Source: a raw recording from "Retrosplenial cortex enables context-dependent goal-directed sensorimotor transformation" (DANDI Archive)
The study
Thirsty head-fixed mice learn to lick for water within 1 s of a brief single-whisker deflection, but only in one of two background noises, which alternate every 20 trials; licking after a tone is always rewarded. The study asks how context changes cortical activity between sensation and movement.

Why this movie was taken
It is one of many sessions, from a calcium-insensitive control mouse (PB197, female, awake; tdTomato, inferred). Brightness changes reflect blood, movement or stray light, not calcium. One panel shows left dorsal cortex through the skull: anterior right, lateral up, midline along the bottom; the top right corner is outside the brain and can flicker. Approximate atlas positions (x from left, y from top, %): whisker S1 (36,42), auditory (26,18), tongue/jaw M1 (74,52), whisker M1/M2 (70,81), retrosplenial (43,90). Grey is dF/F minus each pixel's 25th percentile, -4.0% (black) to +9.2% (white), without haemodynamic, motion or bleaching correction here. 200 frames, 0.15 s apart, each averaging 15 raw frames; single cells are not resolved. Logged: 2.9 s whisker deflection in pink noise (rewarded), lick ~3.3 s, water; 16.3 s tone, lick ~16.9 s, water; 23.8 s no-stimulus trial in brown noise (whisker not rewarded), no lick response. Other movements are not listed. Pixels 27.8 µm (image enlarged 2x); no scale bar.

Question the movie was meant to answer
Without a calcium indicator, does brightness change during the task, and if so when and where?

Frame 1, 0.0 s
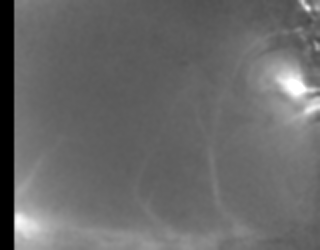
This is the awake mouse's left dorsal cortex, where whisker S1, auditory cortex and the motor areas for whisker and tongue/jaw would link a deflection or tone to a lick. Active neurons normally prompt arterioles to dilate, and over about a second blood volume and oxygenation change. tdTomato, the inferred label, does not report calcium, so spiking cannot brighten it directly. Haemoglobin absorbs light passing through the tissue, so more blood should generally dim the signal and less should brighten it; movement can also change it. The session therefore probes what the blood supply and body add to signals around whisker, tone and lick.

At 0.0 s, before any logged event, the cortex is fairly uniform, slightly above its low-quartile reference, with no focus over whisker S1 or auditory cortex. Branching surface vessels, probably veins draining toward the midline sinus, stand out as thin bright lines, as do the midline and a posterior-medial patch. These vessels probably hold less absorbing blood than at their dimmer moments, though a small brain shift could contribute. The strongest spot lies at the anterolateral edge, beyond tongue/jaw M1; a large vessel, movement or stray light could explain it. One frame cannot show whether any of this is changing.

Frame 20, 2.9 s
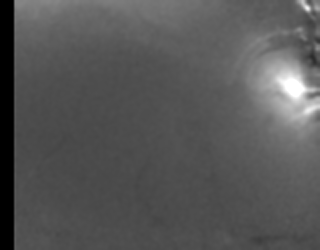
The mouse has probably shifted its face or body before any logged cue, and its cortical veins, midline sinus and posterior-medial patch lose their brightness as it does. Most of the fall comes in a single 0.15 s step near 0.9 s, when the whole cortex dims slightly; the anterolateral edge dims briefly just before. A partial rebound at 2.0 s is gone by 2.4 s, and at 2.9 s the anterior midline is slightly dark.

A step this fast, spread over many areas, is too quick for locally driven arteriole dilation, and in other work veins distend slowly, over tens of seconds, during movement (PMC8802326). A movement that changes the brain's depth or tilt, or briefly raises venous pressure, fits better, but none is logged. The lateral margin is brighter at 2.9 s than at the start while the midline is darker, which favours some displacement, though uneven blood changes could do the same.

Whisker S1 shows no focus at 2.9 s, but the deflection is only just arriving, too early for a blood response. The unsettled baseline will complicate reading whatever follows.

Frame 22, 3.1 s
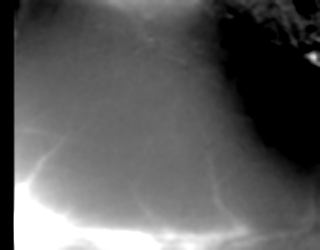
The mouse has probably started to move toward the spout. Within about 0.3 s of the whisker deflection, and before the lick logged at ~3.3 s, the anterolateral cortex darkens from its outer edge toward tongue/jaw M1. The posterior-medial patch and much of the midline brighten past the top of the scale, and retrosplenial cortex rises by about 6%. Both changes begin at 3.0 s and are far larger by 3.1 s.

Stimulus-driven arteriole dilation is too slow and local for this. Jaw, face or trunk muscles tensing before the tongue reaches the spout, shifting or tilting the brain, would better explain opposite changes at opposite ends. Surface vessels brighten along their length, either because blood is pushed out or because displacement blurs their dark contrast. A body part shading the anterior window could add to the darkening.

Whisker S1 brightens only diffusely, without a focus. The anterolateral spot's rapid switch to dark makes movement or stray light likelier than a vessel there.

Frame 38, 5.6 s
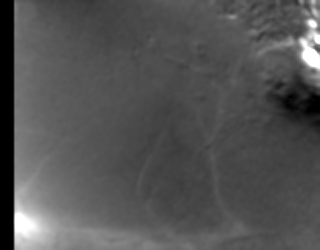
The mouse probably holds a licking posture for about two seconds, then lets it go. After the logged lick at ~3.3 s, the darkening spreads along the lateral margin over auditory cortex and deeper into tongue/jaw M1, while the midline and retrosplenial cortex stay bright. It eases briefly near 4.5 s, returns, and persists through 5.1 s; by 5.4 s only the anterior edge is still strongly dark. Drinking the water could sustain it, though later licks are not logged.

Arterioles and veins would not normally refill and empty so abruptly in opposite directions. The main surface vessels hold their places throughout, making a large sideways brain shift less likely than I implied; tilt, a depth change or shading by the body fits better.

Whisker S1 dims and recovers with the lateral darkening, so its change is probably part of the same movement, and it shows no separate focus. Medial cortex behaves differently: it falls steadily from about +1.8% at 3.1 s to -0.5% at 5.6 s, and thin dark branches become clear within it by about 5.3 s, between whisker S1 and the motor areas. Extra blood about two seconds after licking starts, perhaps in dilating surface arterioles, fits this slower course, although uncorrected motion prevents certainty.

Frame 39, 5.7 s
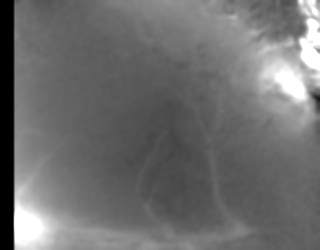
The mouse has probably finished letting go of its licking posture, and the anterolateral edge of its cortex returns to the bright state it held before the whisker deflection. Within a single 0.15 s step, the edge beyond tongue/jaw M1 switches from dark to past the top of the scale, as at 2.9 s, with a weaker halo over neighbouring cortex and along the lateral margin. No lick or stimulus is logged, and a separate face or jaw movement remains possible.

Blood vessels could hardly empty that fast, and without a calcium indicator, motor cortex firing cannot explain it directly. The posterior-medial patch and midline brighten too, so unlike at 3.1 s both ends rise together. A simple tilt fits this less well than a depth change, or light returning as a body part moves away.

The main surface vessels stay in place. Between them, medial cortex remains comparatively dark, and the thin dark branches in it survive the switch almost unchanged. A signal that outlasts so abrupt a movement is more likely to be a lingering blood increase. Whisker S1 again shows no separate focus.

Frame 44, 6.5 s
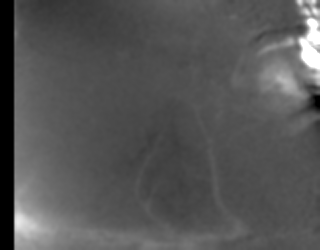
The mouse's face or body probably keeps shifting in small, quick steps, while the slower medial darkening left after licking persists. Between 5.8 and 6.0 s the anterolateral edge beyond tongue/jaw M1 loses most of its brightness in one 0.15 s step, along with the lateral halo, then partly rebounds at 6.3 s and fades again by 6.5 s. That is too quick and reversible for arterioles, but would suit small face or jaw movements, though none is logged.

The posterior-medial patch, midline and surface vessels peak near 5.8 s and ease only slightly until 6.3 s. They then drop in one step at 6.5 s, together with the anterior edge and the rest of the cortex. A step shared by all these regions suggests movement rather than venous refilling, although the anterior edge's separate fall at 6.0 s still points to at least two contributions.

Medial cortex hardly changes until that last step, and its dark branches persist throughout, about three seconds after the lick, as dilated arterioles might. Whisker S1 dims with its neighbours, without a focus.

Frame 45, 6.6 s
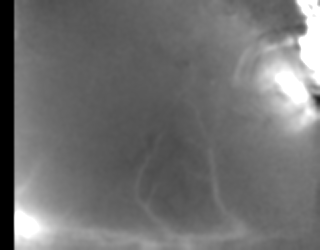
The mouse has probably moved its face, jaw or body again, reversing the drop of 0.15 s earlier, with no stimulus or lick logged. Within one 0.15 s step the anterolateral edge beyond tongue/jaw M1 turns very bright, and the posterior-medial patch saturates. The midline and surface veins brighten with them, to about their level at 6.3 s, while the rest of cortex, including whisker S1 and auditory cortex, rises only slightly and without a focus.

Arterioles could not change this fast at opposite ends of the cortex. The joint rise repeats the 5.7 s pattern, favouring one recurring mechanical cause, such as a small depth change or light let in by a moving body part. Curved bright and dark lines near the anterolateral edge would fit a slightly displaced boundary or vessel, while the large medial veins keep their places. A brief fall in venous blood could add to the veins' brightening.

The dimming at 6.5 s was therefore momentary. The dark branches in medial cortex are paler but still present, again outlasting a quick movement, which supports a slower blood signal there.

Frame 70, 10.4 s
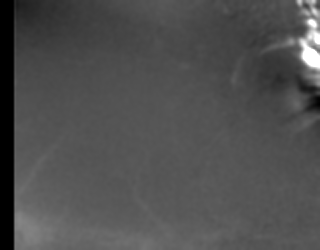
The cortex probably clears the extra blood that followed licking, and the mouse then shifts toward a different, quieter posture. The dark medial cortex between the veins evens out by 7.2 s and its thin dark branches are gone by about 7.5 s, some four seconds after the lick, as narrowing arterioles and a draining blood increase would predict. The veins, midline and posterior-medial patch stay bright to 8.7 s, with a dip in the patch near 7.9 s.

Near 8.9 s the veins, midline and patch lose about half their brightness in one 0.15 s step, as the posterior-lateral cortex dims too. Movement fits that step better than venous refilling, although the slower fade that follows to 10.4 s could include refilling. The anterolateral edge beyond tongue/jaw M1 takes a different course: it dims by 8.7 s, is bright again at 9.2 s, when the posterior patch has already faded, and turns dark only by 10.4 s. This separation weakens my single mechanical cause at 6.6 s, and a small face or jaw movement could explain the anterior switches.

With no logged event, whisker S1 and auditory cortex show no focus.

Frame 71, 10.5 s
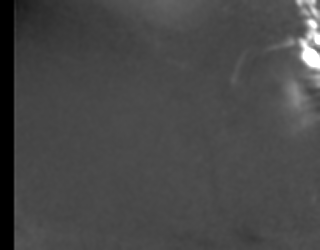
The mouse has probably made a small, quick movement of its face, jaw or body, with no lick or stimulus logged. Within one 0.15 s step, the dark anterolateral edge beyond tongue/jaw M1 lightens and a bright patch forms beside it, while the anterior part of the lateral margin brightens slightly and auditory cortex dims. The midline and posterior-medial patch dim, the surface veins almost vanish into the tissue, and small dark spots appear along the anterior midline.

Opposite changes at the two ends recall the start of licking at 3.1 s, but with the sign reversed and much weaker, and they move the cortex partway toward its pattern at 2.9 s. A slight tilt settling back toward the pre-lick posture fits. Arterioles could not act this fast, although a venous pressure pulse could help darken the veins. The anterior darkening at 10.4 s was therefore brief, and the final vein fade need not be slow refilling, as I implied.

Whisker S1 dims slightly with its neighbours, without a focus.

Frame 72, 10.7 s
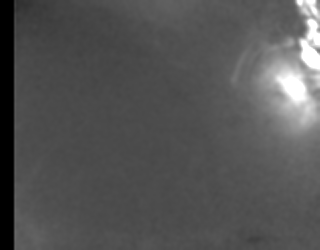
The mouse has probably completed the movement begun at 10.5 s, and the cortex comes close to its pattern before the whisker deflection, at 2.9 s. Within 0.15 s, the faint patch beside the anterolateral edge passes the top of the scale, and a smooth halo spreads toward tongue/jaw M1. No lick or stimulus is logged. Blood leaving vessels would be unlikely to brighten one spot this much, this fast, and motor cortex firing has no calcium indicator to report it.

Unlike at 5.7 and 6.6 s, the anterior brightening comes almost alone: the midline and posterior-medial patch lighten only slightly, and the medial veins stay nearly invisible. A whole-brain tilt or depth change therefore fits less well than light scattered into the anterior tissue by the face or a paw, perhaps moving back to a position it held earlier. The curved boundary there stays in place but gains a second faint arc, so slight local displacement remains possible.

Whisker S1 and auditory cortex barely change, showing no focus and no evident new blood response.

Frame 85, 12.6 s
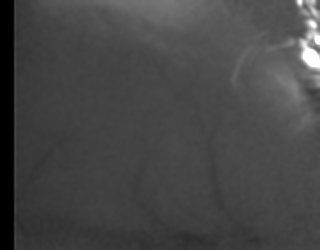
The mouse's brief movement subsides, and at the end of this interval its cortical veins and midline sinus may fill with more light-absorbing blood. The anterior glow beside tongue/jaw M1 falls to about +5% by 10.9 s and is nearly gone by 11.3 s, while the arc beside it persists, which still fits light scattered by a moving face or paw. The posterior-medial patch lightens briefly at 11.3 s as the cortex rises slightly.

From 12.2 to 12.6 s the cortex dims, and the medial veins, nearly invisible until then, emerge as thin dark lines along with a dark midline. These lines lack the bright partner edges a sideways shift would leave, so extra venous blood fits, although a small depth change sharpening the vessels could look the same. Meanwhile the posterior-lateral and auditory cortex dim, the anterior part of the lateral margin brightens and a weak anterior halo returns, so posture is probably changing too, perhaps raising venous pressure. No lick or stimulus is logged, and whisker S1 dims with its neighbours, without a focus.

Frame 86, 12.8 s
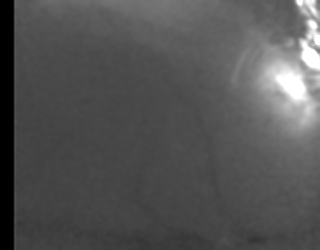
The mouse has probably made another quick movement of its face, jaw or a paw, repeating the 10.7 s brightening about two seconds later and again restoring a pattern close to that before the whisker deflection, with no stimulus or lick logged. Within one 0.15 s step, the weak halo beyond tongue/jaw M1 passes the top of the scale at its core and spreads smoothly into neighbouring cortex. Again the posterior-medial patch barely joins in, so scattered light or local displacement at the anterior edge fits better than a whole-brain tilt. A short bright line there vanishes while a second faint arc appears, which suggests that something near the edge has shifted.

The dark medial veins weaken unevenly in the same step: the posterior one nearly vanishes, but the most anterior one keeps most of its contrast and the midline stays dark. Part of the 12.6 s darkening therefore reverses too quickly for anything but posture, depth or pressure, while what remains still allows some venous filling. Whisker S1 and auditory cortex barely change, without a focus.

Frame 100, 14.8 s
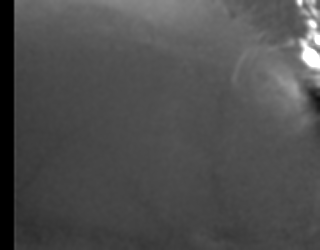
The mouse probably relaxes from its last quick movement into a quieter posture, then begins another small adjustment at the end. The glow beyond tongue/jaw M1 fades to about +3% by 13.2 s and is almost gone by 13.5 s, much as after 10.7 s. The curved arc beside it stays in place, so a face or paw scattering less light still fits better than lasting displacement.

Meanwhile the midline, dark through 13.8 s, lightens by 14.1 s, and the remaining medial vein blends into cortex that brightens slightly until 14.6 s. This slower, roughly one-second course could be venous blood draining as the body relaxes, though a small depth change remains possible.

At 14.8 s medial, posterior and auditory cortex dim again and faint dark vessels return, while the most anterior part of the lateral margin brightens and a dark spot appears at the anterior edge. These simultaneous opposite changes suggest renewed movement, with nothing logged and the tone still 1.5 s away. Whisker S1 and auditory cortex show no focus.

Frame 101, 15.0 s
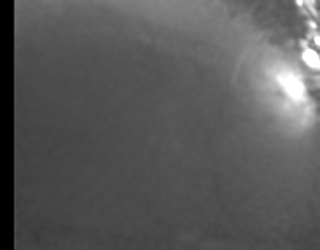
The mouse has probably repeated the same brief face, jaw or paw movement, now for the third time at intervals of just over two seconds (10.7, 12.8, 15.0 s). The tone is still 1.3 s away, so no logged cue evokes it. Within one 0.15 s step, the tissue edge beyond tongue/jaw M1 passes the top of the scale with a smooth halo, the dark spot beside it lightens, and the short bright line there vanishes while a second faint arc appears.

As at 12.6 to 12.8 s, dimmer cortex with faint dark vessels and a brighter anterior lateral margin came just before. The posterior and middle vessels now fade again, while the most anterior one keeps its faint darkness. This repeated order suggests one stereotyped movement in two phases, perhaps a posture shift and then light scattered by a moving body part, but the vessel that stays dark leaves a small venous contribution possible.

Whisker S1 and auditory cortex barely change, without a focus, so the brightening itself gives no sign of a cortical blood response.

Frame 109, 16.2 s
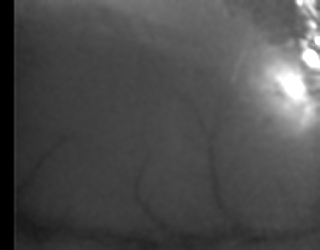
The cortical veins and midline sinus may fill with more light-absorbing blood just before the tone, while the mouse keeps making brief face, jaw or paw movements. The glow beyond tongue/jaw M1 peaks at 15.2 s, fades partly by 16.1 s, then passes the top of the scale again at 16.2 s, about 0.1 s before the tone, so the tone did not evoke it. This shorter gap breaks the roughly two-second rhythm I described.

The most anterior medial vein darkens first, at 15.3 s, eases, and then deepens abruptly at 15.8 s together with the other veins and the midline, as the cortex dims. All stay dark through the new glow. At 12.8 and 15.0 s the glow coincided with some veins fading, so I tied the two together too firmly; venous filling is again plausible. The lines lack bright partner edges, arguing against sideways shift, but a depth change could still sharpen them.

Whisker S1 and auditory cortex dim with their neighbours, without a focus, so the tone will arrive on a falling baseline.

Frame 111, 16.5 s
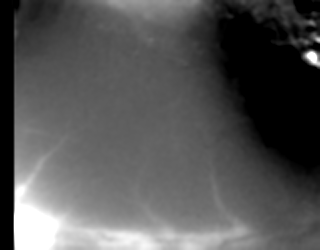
The mouse has probably begun its reach for the spout: the 3.1 s pattern returns about 0.2 s after the tone and some 0.4 s before the logged lick. At 16.4 s the anterior glow is already shrinking and the dark veins are nearly gone. By 16.5 s the cortex beyond tongue/jaw M1 has fallen below the scale, while the posterior-medial patch saturates and the midline and veins turn bright.

A tone and a whisker deflection enter different sensory areas, so the shared pattern points to the common action, probably jaw, face or trunk muscles tensing, with brain tilt or shading by the body. Sounds alone can evoke startle-like body movements within 50 ms in head-fixed mice (PMC9905016), so the first part could also be a reaction to the tone. Arterioles could not respond so fast. The veins' reversal from dark to bright in 0.3 s also weakens the venous filling I revived at 16.2 s, although movement could change venous pressure.

Auditory cortex and whisker S1 lighten only diffusely, without a focus. In a calcium-reporting mouse, this pre-lick change could be mistaken for suppressed motor cortex and active retrosplenial cortex.

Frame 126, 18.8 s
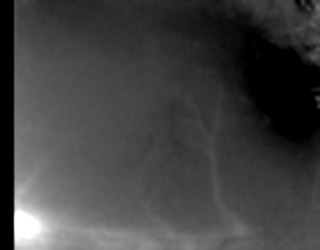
The mouse probably holds its licking posture through the logged lick at ~16.9 s and the water, then begins to release it. The darkening beyond tongue/jaw M1 spreads over the lateral margin to auditory cortex by 17.2 s, as the posterior-medial patch and midline reach their brightest. Both persist to 18.3 s, and by 18.8 s the lateral margin has partly recovered and the patch has shrunk. This plateau repeats the whisker trial's despite a different cue, supporting a posture shared by drinking, through tilt or body shading.

Beneath it, central and medial cortex dim gradually from 17.2 s. By 18.4 s thin dark branches show between whisker S1 and the motor areas, and they are clear at 18.8 s. They lie where the branches after the whisker-trial lick lay and run among the still-bright veins with the opposite sign. In other work movement-driven arterial dilation peaks within a few seconds (PMC8802326), so arterioles dilating and extra tissue blood would explain both the site and the delay of one to two seconds, although changing posture still confounds the timing. Whisker S1 dims with its neighbours, without a separate focus.

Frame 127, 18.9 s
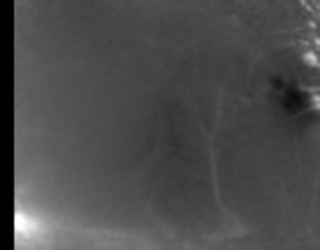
The mouse probably lets go of its licking posture here, about 2.0 s after the logged lick, much as it did about 2.3 s after the lick on the whisker trial. Within one 0.15 s step, the cortex around tongue/jaw M1 recovers almost to the level of its neighbours, leaving only two small dark spots at the anterior edge. The posterior-medial patch shrinks and the midline dims slightly. Blood could not leave one end and fill the other this fast, so tilt easing or a body part uncovering the window fits better.

The darker medial cortex and the thin dark branches between whisker S1 and the motor areas barely change through this switch. A signal that survives such a large posture change is more likely to be extra blood, perhaps in dilated arterioles on the surface, although the remaining vein brightness shows that posture or venous blood has not fully reset. Whisker S1 and auditory cortex show no focus.

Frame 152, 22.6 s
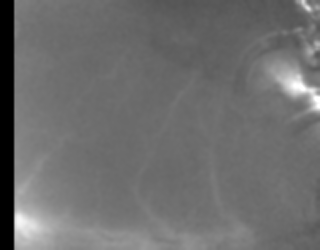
The cortex probably clears the extra blood that followed licking, while the mouse goes on making small movements. The thin dark branches between whisker S1 and the motor areas weaken from 19.5 s, are still faintly present at 21.0 s and are gone by 21.5 s, about 4.6 s after the lick, much as after the first lick and as expected if dilated arterioles had narrowed again. A thin bright line that crosses the area at 22.6 s looks like an extension of a medial vein, so it says little about those arterioles.

The medial veins and midline brighten to 20.1 s, then mostly fade by 21.6 s as the cortex dims. More oxygenated blood draining from active tissue could brighten veins at some wavelengths, so their brightness need not mean less blood, as I assumed.

Beyond tongue/jaw M1, the edge turns bright by 19.5 s, drops for a moment near 20.6 s, and saturates at about 20.9 s and again at 21.8 s. At 21.8 s the posterior-lateral and posterior-medial cortex suddenly dim while the edge brightens, and at 22.1 s they rebound. Steps this quick and opposed fit unlogged face or body movement. At 22.6 s the cortex brightens broadly and the edge gains a dark arc, so slight displacement is likely. Whisker S1 and auditory cortex show no focus.

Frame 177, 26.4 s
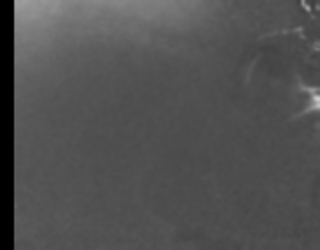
The mouse keeps making small movements through the no-stimulus trial at 23.8 s, but the sustained licking pattern never appears, as expected without a logged lick. A weak version lasts only one 0.15 s frame at 23.1 s, before the trial: the edge beyond tongue/jaw M1 darkens as the posterior-medial patch, midline and veins brighten. So this pair of opposite changes does not need a lick, though its two-second form has followed both logged licks.

At 23.3 s the whole cortex, veins and midline drop in one step. They recover by 23.6 s, before the trial time, hold to about 24.3 s and fade by 25.2 s, mostly near 24.8 s. The rebound therefore precedes the trial and neither a cue nor trial timing explains it; posture or arousal-linked blood changes could. The vessel crossing between whisker S1 and the motor areas rises and falls with the veins, as a vein would.

From 25.2 to 25.8 s the anterior halo glows without the posterior patch, and faint dark veins appear as it fades, at about 25.8 s; both are nearly gone by 26.4 s. The lateral margin stays bright, so posture has probably shifted. Whisker S1 and auditory cortex show no focus, and no dark branches like those after the licks form.

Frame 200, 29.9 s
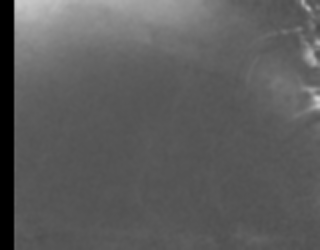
The mouse keeps making small face, jaw or body movements after the no-stimulus trial, again without the two-second licking pattern. The anterolateral edge beyond tongue/jaw M1 glows weakly near 27.7 s, darkens in one spot at 28.2 to 28.4 s and glows again, strongly, at 29.3 to 29.4 s. The posterior-medial patch never saturates with that darkening, unlike during licking.

At 28.5 to 28.7 s the midline sinus, posterior-medial patch and medial veins darken together while the cortex between them holds steady, then partly recover by 29.0 s and nearly fully by 29.3 s as the anterior glow returns. Blood-rich structures darkening alone suits a brief rise in venous blood, perhaps from body muscles tensing, but a depth change remains possible. The glow follows more than half a second later rather than in the next step, so this only loosely resembles the order at 12.6 to 12.8 s.

The lateral margin brightens gradually, probably a posture drift. Whisker S1 and auditory cortex show no focus. Across the session, brightness clearly changes without a calcium indicator, most strongly around licking at the anterolateral and posterior-medial edges.

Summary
In this awake mouse, the cortex's brightness depends on haemoglobin absorbing light and on the body moving brain or light; spiking has no calcium reporter. On both lick trials one pattern recurs: within about 0.2 s of the whisker deflection (3.0-3.1 s) or tone (16.4-16.5 s), before the logged lick, cortex around tongue/jaw M1 darkens while midline and posterior-medial cortex brighten. It lasts about two seconds, clearing by 5.6 and 18.9 s, probably as the mouse tenses, licks and relaxes. Beneath it, medial cortex dims more slowly, and thin dark branches appear between whisker S1 and the motor areas after both licks. They outlast the abrupt end of the posture and are gone by about 7.5 and 21.5 s, probably as extra blood clears. Between trials the anterolateral edge switches on and off in single 0.15 s steps; its bright state at 10.7, 12.8, 15.0 and 16.2 s resembles that before the whisker deflection, so it may be a resting position of face or body. Surface veins swing from bright to dark (0.0, 12.6, 16.2 s) and back (16.5 s), through venous blood, depth change or both. By 29.9 s they are nearly invisible.

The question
Partly answered. Brightness clearly changes without a calcium indicator, and the largest sustained changes surround licking: anterolateral cortex falls below the -4.0% limit while the posterior-medial patch exceeds +9.2% and retrosplenial cortex gains about 6% (3.1 and 16.5 s, before the lick), spreading laterally to auditory cortex until about 5.1 and 18.3 s. Slower medial dimming follows (5.1-6.5, 18.4-21 s). Whisker S1 and auditory cortex show no separate focus. In other sessions the pattern returns with licks in this mouse and two other control mice, for 1.5-2 s when water is given but only 0.3-0.6 s after two unrewarded licks, so drinking probably sustains it; whisker deflections without a logged lick did not produce it. It is not exclusive to logged licks: weaker anterior darkenings of over a second occurred in this mouse with none logged, and a one-frame version appears here at 23.1 s. One trial of each type, with no whisker deflection in brown noise, cannot test context or separate blood from movement.

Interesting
1. The same dark branches form after both licks, and in another session of this mouse after two watered licks but not clearly after an unrewarded one. Arterioles dilating during drinking or arousal would fit their site, delay of one to two seconds and opposite sign to the veins. Moderate to high confidence for extra blood, moderate for arterioles. Test: motion-corrected imaging at a haemoglobin-isosbestic wavelength, averaged over rewarded and unrewarded licks, with arteriole diameters measured.

2. Medial veins and midline reverse from dark (16.2 s) to bright (16.5 s) as the mouse prepares to lick, and darken alone at 28.5-28.7 s. Muscle tensing might change venous pressure, but veins usually distend over tens of seconds during movement (PMC8802326), so brain displacement, added light or oxygenation could contribute. Low confidence. Test: track focus and vein diameter, with two-wavelength reflectance and trunk-muscle recordings.

3. Anterolateral brightening at 10.7, 12.8 and 15.0 s recurs about every two seconds, twice just after dark veins appear; 16.2 s breaks the rhythm. It may be a face or paw returning to one position. Moderate confidence for movement, low for rhythm. Test: synchronised face and paw video with the window shielded from stray light.

